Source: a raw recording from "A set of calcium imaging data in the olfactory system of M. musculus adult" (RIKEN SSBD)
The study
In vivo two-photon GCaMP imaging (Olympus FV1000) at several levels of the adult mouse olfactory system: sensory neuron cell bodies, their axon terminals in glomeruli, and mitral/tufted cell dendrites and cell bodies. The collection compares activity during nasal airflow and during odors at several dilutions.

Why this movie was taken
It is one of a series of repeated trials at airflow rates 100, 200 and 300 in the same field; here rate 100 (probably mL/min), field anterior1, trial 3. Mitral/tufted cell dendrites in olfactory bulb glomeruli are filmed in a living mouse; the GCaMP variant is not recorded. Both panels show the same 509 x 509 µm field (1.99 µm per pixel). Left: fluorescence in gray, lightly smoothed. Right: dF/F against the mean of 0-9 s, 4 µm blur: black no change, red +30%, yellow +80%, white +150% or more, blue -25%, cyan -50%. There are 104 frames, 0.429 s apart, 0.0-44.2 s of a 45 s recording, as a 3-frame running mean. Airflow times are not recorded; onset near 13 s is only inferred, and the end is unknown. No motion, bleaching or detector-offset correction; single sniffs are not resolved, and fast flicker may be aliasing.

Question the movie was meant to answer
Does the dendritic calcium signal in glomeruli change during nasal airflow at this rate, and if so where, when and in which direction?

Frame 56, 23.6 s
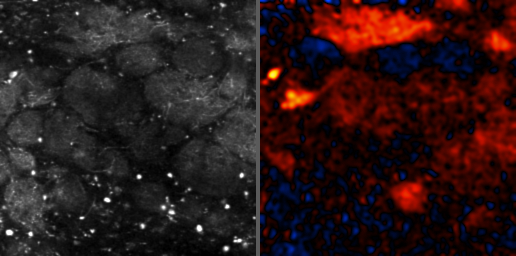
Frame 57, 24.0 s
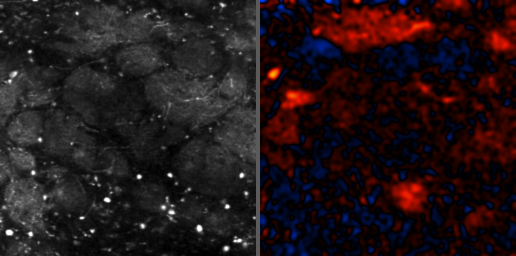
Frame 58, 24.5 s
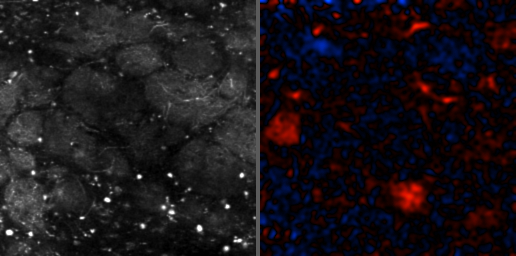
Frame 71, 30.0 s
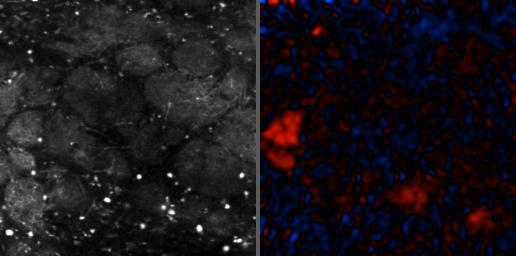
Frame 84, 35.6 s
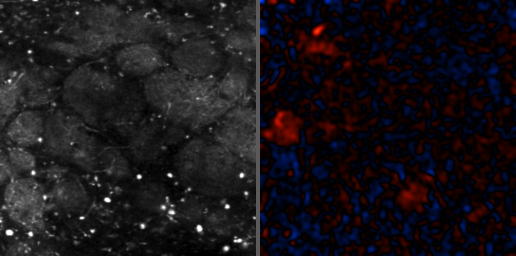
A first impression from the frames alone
The late-active set is nearly the complement of the strongly driven set. Seen: after 24.5 s the strongest surge responders are quiet, while late activity appears where the surge was absent, weak or followed by suppression (round left-edge, upper-left patch, lower-right patch, ring-enclosed glomerulus), or where it peaked late or faded slowly (lower-middle, small left-edge). The notes treat these sites separately. Inference: strong drive may leave adaptation or long-lasting inhibition that silences resting fluctuations, while weakly driven tufts are free to fluctuate or are disinhibited, so the bulb's activity map could partly invert after a stimulus. The lower-right and small left-edge sites also fluctuated before the surge, so intrinsically restless tufts may simply be poor airflow responders.

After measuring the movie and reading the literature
One glomerulus responds after nasal airflow stops
In six of six movies of one mouse, a glomerulus that airflow hardly excited shows a slow calcium rise once the presumed airflow ends, two others do so less consistently, and the strongly driven glomeruli simply return to their usual quiet level.

The first reader saw that after about 24.5 s the glomeruli most strongly driven at 13 s are quiet while a few others become active. The sites exist in this movie: round left-edge has a surge of 0.09 and a late mean of 0.17, lower-right 0.03 and 0.12, whereas top, central and large right glomeruli have surges of 1.6-2.1 and late means within 2% of baseline. The late map is similar in all five other movies opened (block r 0.63-0.83).

"Near complement" overstates it. Surge and late mean are not significantly correlated in any of six movies (-0.03 to -0.38), and are about uncorrelated on unselected blocks. Two of the six named sites are strong responders, and two weak responders stay quiet.

The proposed cause fails. Strong responders are not silenced: residual fluctuation after the surge is 1.22 times that before, as in weak responders (1.24), unrelated to surge size. They were quiet from the start. Surge predicts pre-surge variance as well as late variance, and the latter relation nearly vanishes under control (-0.01 to -0.17), the reader's own refutation test.

What remains is narrower. Strong responders drop together at 23.6-24 s, presumably airflow offset. Round left-edge then climbs from near baseline to a peak at 27.5-29.2 s in 6 of 6 movies: 0.23-0.33 in four rate-100 movies, 0.55 and 0.53 in one each at 200 and 300. Its surround hardly changes. Lower-right rises in 4 of 6, ring in 3 of 6, upper-left patch in 1 of 6, and none of 17 other glomerular ROIs does in any movie. Lower-middle is a slowly decaying ON response; small left-edge is a restless site with no locking.

I conclude (about 70%) that the late activity is mostly stereotyped and stimulus-locked, OFF-like in round left-edge. Not tested: OFF-locking needs varied airflow durations; breathing and returning odor need a respiration trace; release of inhibition needs manipulation. Against it: lower-right already starts rising during flow at rate 100, round left-edge is not below baseline in flow, and some sites without a late rise also correlate between trials (0.43-0.46). Drift, the 3-frame mean and neuropil bleed do not explain round left-edge.

The nearest paper opened, PMC13066794, reports separate, inverted ON and OFF glomerular sets for odors. Here the sets are distinct but not inverted (69-89°). Airflow as the stimulus, and a possible growth with flow, are what is left as new, from one field of one animal. The likely source paper could not be read.

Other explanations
1. First reader: surge silences resting fluctuations in strong responders (about 5%). Against: trial-residual SD late/pre is 1.22 in strong and 1.24 in weak responders; ratio vs surge rho -0.11 (p 0.63); pre vs late residual SD rho 0.93. For: small late dips in some strong sites (right small -0.020, t -3.3), but right lower and s170 are slightly raised (0.013, 0.025).

2. Intrinsically restless tufts that respond poorly to airflow: about 85% for the VARIANCE relation, about 10% for the late mean rise. For: surge vs pre-SD -0.29 to -0.54; small left-edge fluctuates before and after without locking (late r -0.10). Against for the mean: round left-edge 6/6, lower-right late mean raised 5/6.

3. Slow decay of an ON response: about 90% for lower-middle only. Not for round left-edge, which was flat at 21-23 s.

4. Breathing change or returning ambient odor after offset: about 25% as the trigger. No trace exists, so it cannot be tested.

5. Long-latency ON response (about 15%; most relevant to lower-right, which starts to rise during flow at rate 100). Needs varied durations; not available.

6. Processing artefact (under 5%). Drift at most 0.3 px. The surround of round left-edge rises only 0.05-0.38 gray units against 2.5-5.9 inside, so not neuropil bleed; in 300_2 the surrounds of ring and lower-right carry about a quarter of the rise, and the upper-left patch is barely above its surround (below it in 200_1). A 3-frame mean (1.3 s) cannot make a rise lasting over 10 s. Single optical plane, no projection. Detector offset is unknown, so dF/F SIZE at dim sites is uncertain, not its sign.

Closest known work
Nearest: PMC13066794 (passages opened). Two-photon imaging of M/T glomerular dendrites in Thy1-GCaMP6f mice; odors activate nearly mutually exclusive ON and OFF ensembles, anticorrelated (median angle 123.8°), persistent, tentatively attributed to release of inhibition. SAME: structure, mostly separate late set, persistence over seconds. DIFFERENT: airflow without a named odor; angles here 69-89°, distinct but not inverted; strong responders not clearly suppressed. It says dependence on concentration remains untested. Left as new: the airflow stimulus, and a possible growth with flow rate.

PMC3578271 (passages opened): odor-offset responses in mouse juxtaglomerular neurons, proved by varying stimulus duration, the test missing here.

PMC8691435 (passages opened): clean airflow excites and inhibits honeybee antennal-lobe glomeruli; excitation grows with flow. No post-offset map in the passages read.

PMC11908152 (passages opened): stronger excitation goes with stronger suppression in subsets of mouse M/T glomeruli.

PMC3610170 (passages opened): apparent offset responses in awake mice can come from sniff bursts.

PMC3027679 (abstract only): nasal flow rate shapes rat bulbar odor responses. PMC5719977 (keyword look, no matching passages).

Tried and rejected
First high-pass variance measure leaked the surge onset into the pre window (surge vs pre rho 0.87-0.98); discarded and replaced by windows cut before detrending and by trial-mean-removed residuals. Within-weak-responder correlations (-0.62 to -0.83, n 6-9) not used: few, hand-picked ROIs. 'Suppressed during flow predicts later rebound' among weak responders: not found (rho +0.48, wrong sign). Population inversion as in PMC13066794: not found (angles below 90°). My first version called four sites a robust OFF set; the per-movie criterion left one at 6/6 and the upper-left patch at 1/6, so the claim was narrowed.

